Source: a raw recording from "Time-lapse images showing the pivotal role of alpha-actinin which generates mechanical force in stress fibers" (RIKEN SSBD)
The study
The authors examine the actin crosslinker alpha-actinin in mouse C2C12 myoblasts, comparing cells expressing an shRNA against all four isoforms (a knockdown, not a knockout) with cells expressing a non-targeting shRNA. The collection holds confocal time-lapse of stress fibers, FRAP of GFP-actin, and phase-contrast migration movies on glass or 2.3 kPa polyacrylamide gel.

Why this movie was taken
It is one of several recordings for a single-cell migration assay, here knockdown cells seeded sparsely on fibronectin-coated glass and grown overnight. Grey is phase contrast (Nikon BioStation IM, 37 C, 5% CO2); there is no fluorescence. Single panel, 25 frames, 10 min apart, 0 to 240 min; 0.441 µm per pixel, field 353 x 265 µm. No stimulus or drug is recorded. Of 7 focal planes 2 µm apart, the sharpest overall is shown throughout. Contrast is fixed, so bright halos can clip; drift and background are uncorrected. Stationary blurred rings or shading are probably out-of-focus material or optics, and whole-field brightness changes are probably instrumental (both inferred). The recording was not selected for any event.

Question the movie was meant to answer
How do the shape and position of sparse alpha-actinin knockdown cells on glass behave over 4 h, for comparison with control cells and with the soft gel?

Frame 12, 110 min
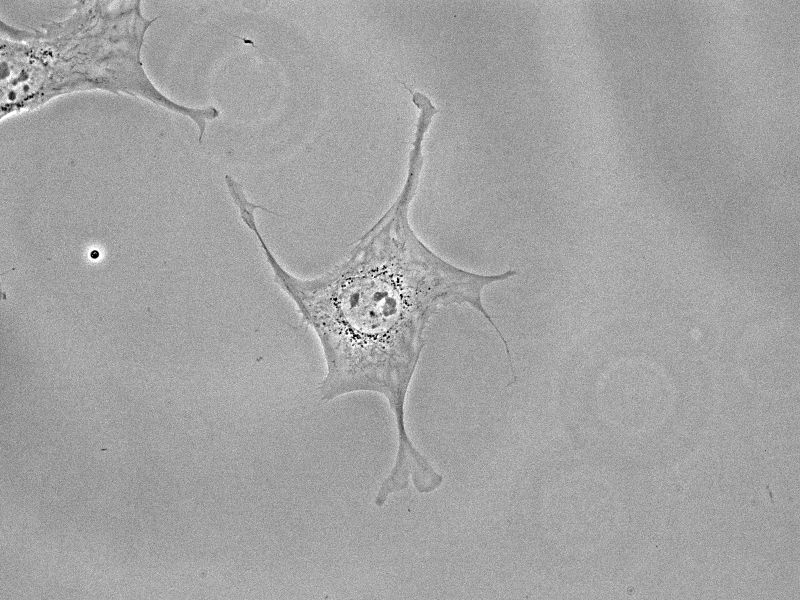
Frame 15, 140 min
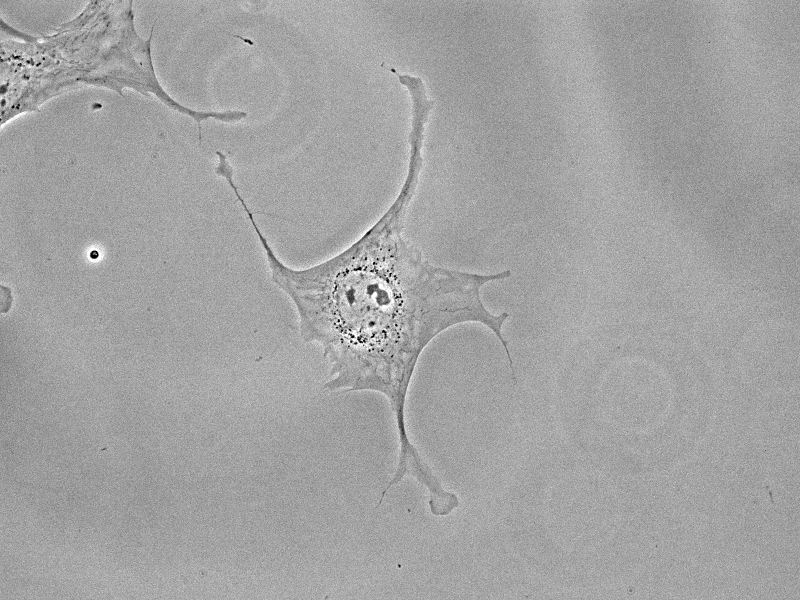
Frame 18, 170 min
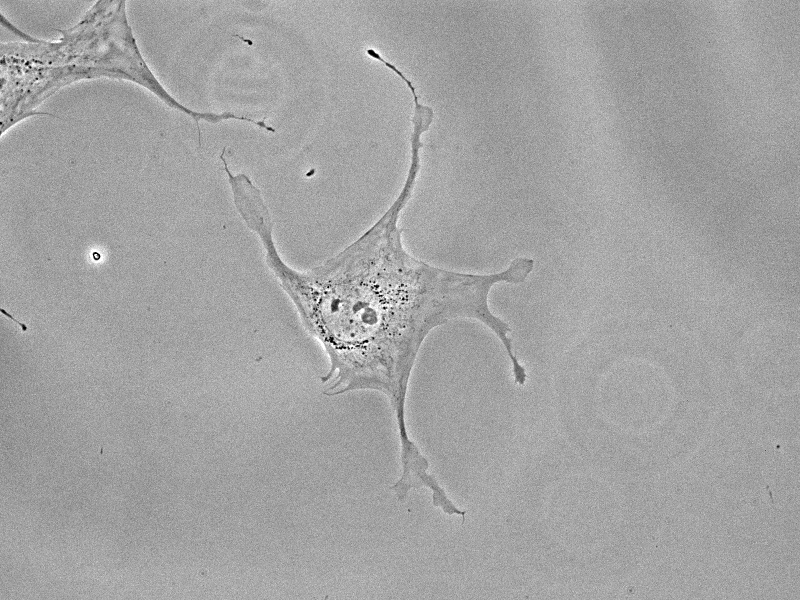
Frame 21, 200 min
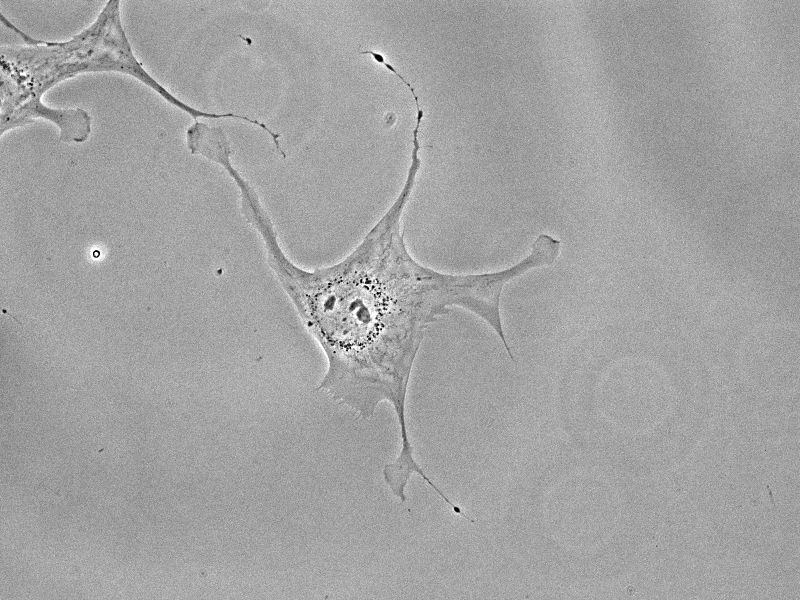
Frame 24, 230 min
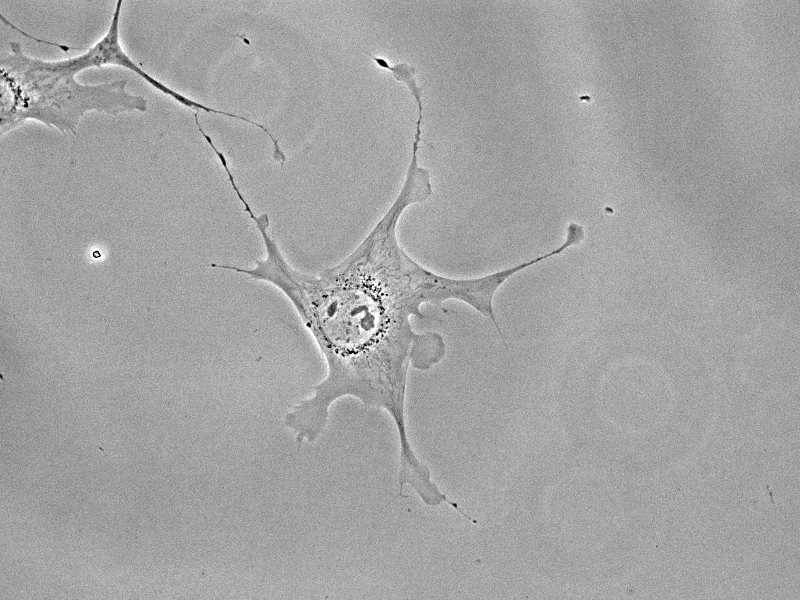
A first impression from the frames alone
Lamellar fans repeatedly travel outward along the same arm, collapse at the tip and start again from nearer the body. Seen: on the fork, fans are at or near the far tip at about 120, 150, 180 and 240 min, with beaded or thinned thread in between. On the blunt arm, a fan behind the tip at 130-140 min reaches the tip by 150 min, and another series runs out at 210-240 min. The shaft is often thinner after a fan passes. Known: actin waves of about 2-3 µm/min run outward along neurites, and earlier notes found similar speeds here. Inference: each arm may behave as an excitable track with a recovery time of roughly 30 min, so it lengthens in steps instead of continuously. Fans also occur in control companion movies, so the knockdown may not cause them, but the recurrence interval could still differ.

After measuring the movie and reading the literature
Fans appear to run out along cell arms
Thin sheet-like fans repeatedly appear on two long arms of one muscle-precursor cell and seem, in three picture series, to move outward to the tip; control cells make similar fans, and the pictures are too far apart to prove that single fans travel.

Two claims do not stand. A 30-min recovery time is unsupported, and outward travel is not statistically established: in a width kymograph tested against frame shuffling, 1 of 4 arms gave p below 0.05 (fork, 0.031), none after correction; the blunt arm gave 0.11 and two control arms 0.073 and 0.47, the last with a slightly inward best shift. The test misses some travel apparent by eye, so it does not exclude it.

What is seen is narrower. On two arms of one knockdown C2C12 cell, flat fans recur, and collapse leaves thin, often beaded thread. Three series of three frames show fronts further out each time: 40, 58, 76 um on the fork and 73, 80, 97 and then 55, 66, 86 um on the blunt arm, the last reaching a dark bulb that had not moved. Eleven hand-read steps give a median 1.8 um/min, but only outward pairs were chosen. Against them, a blunt fan sat at the tip for 50 min, one at 170 min never reached it, and the fork front fell from 58 to 52 um at 220-230 min.

Intervals between fans at the tip are 50, 30, 30, 60 min on the fork and 40, 30, 90 on the blunt arm, with no 30-min autocorrelation peak. The tip advanced at least 6 um in 8 of 9 arrivals, but the fan is itself the tip; 3 of 7 then retracted by 10 um or more. Distal width and tip change correlate inconsistently.

Could the imaging produce it? The main movie is one fixed focal plane, with no repeated frames and no evident drift, so projection or averaging is not the cause. Sampling every 10 min could turn separate lobes into apparent travel, and fixed straightened strips cut off wide lobes. NT_3 changes plane at 110 min, just before its clearest series.

Similar fans occur in 5 of 5 other movies. Travel appears by eye in 2 of 2 controls and was not measured in the three other knockdowns. So fans do not require the knockdown; rates were not compared.

The nearest known paper opened is on growth-cone-like actin waves in young neurites, 2-3 um/min, one or two per hour (PMC4805541); intervals there average 27 min with large spread on narrow stripes (PMC5372798). C2C12 and other cells on fibres show ruffles likened to actin waves, at 6.58 um/min (PMC7374753). What remains new is only the setting. Actin, excitability and cause are untested. The probable source paper could not be read.

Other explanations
1. Independent local lamellipodia that form and collapse, linked by eye into travel (about 30%). For: 10-min gaps; no arm significant after correction; lobes on both sides of the shaft in controls. Against: three ordered three-frame series.
2. Ordinary tip growth and retraction with thinning of the shaft under tension (about 10%). For: blunt fan at the tip 0-50 min, and beading. Against: fans clearly behind a stationary bulb at 170, 210, 220 and 230 min.
3. Excitable track with a fixed recovery of about 30 min (under 10% as a specific claim). For: two 30-min intervals in a row on the fork. Against: 50, 60 and 90-min gaps, no autocorrelation peak. Supply from the body fits equally.
4. Effect of alpha-actinin loss on occurrence: disfavoured, as 2 of 2 controls show fans; rate not measured.
5. Drift, duplicated frames: not the cause.

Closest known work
Nearest: PMC4805541 (opened, passages): hippocampal neurites; growth-cone-like actin waves move outward at 2-3 um/min, 1-2 per hour, widen the shaft, and tips grow on arrival and later retract. Same: shape, direction, similar speed, irregular recurrence. Differs: neurons, labelled actin, sampled every 2 min. Left as new: only an unlabelled, coarsely sampled resemblance in C2C12 on flat glass.
PMC5372798 (opened, passages): inter-wave interval 27.1 +/- 16.8 min on 2 um stripes, scaling with neurite width; supply from the soma proposed. Same: interval scale. Differs: neurons; offers an alternative to local recovery.
PMC7374753 (opened, passages): fibroblastic cells including C2C12 on suspended fibres; ruffles resembling cyclic actin waves advance at 6.58 um/min. Differs: fibres, faster. It cites Guetta-Terrier 2015, not opened.
PMC5741660 (abstract only): waves cause transient growth-cone retraction and do not boost outgrowth; against stepwise lengthening as a general effect.
PMC3914813 (abstract only): transient lamellipodia, and protrusions travelling along the cell edge.

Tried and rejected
Threshold segmentation of the faint fans failed because shading and halo dominated. The first edge-tracing kymograph invented width beyond the tip; automatic tip finding was wrong on several frames, particularly in NT_3, so its p values (fork 0.013, blunt 0.30, NT_3 0.15, NT_2 0.77) were discarded. The rerun with hand-set tips is the one reported.
Needed and not possible here: persistence of one fan between frames (needs seconds to 1-min sampling), actin or Rac label, Arp2/3 inhibition. Needed and not done: unbiased interval count in knockdown versus control, since control arrivals overlap at 10 min. Fronts, arrivals and tips were read by one unblinded reader.

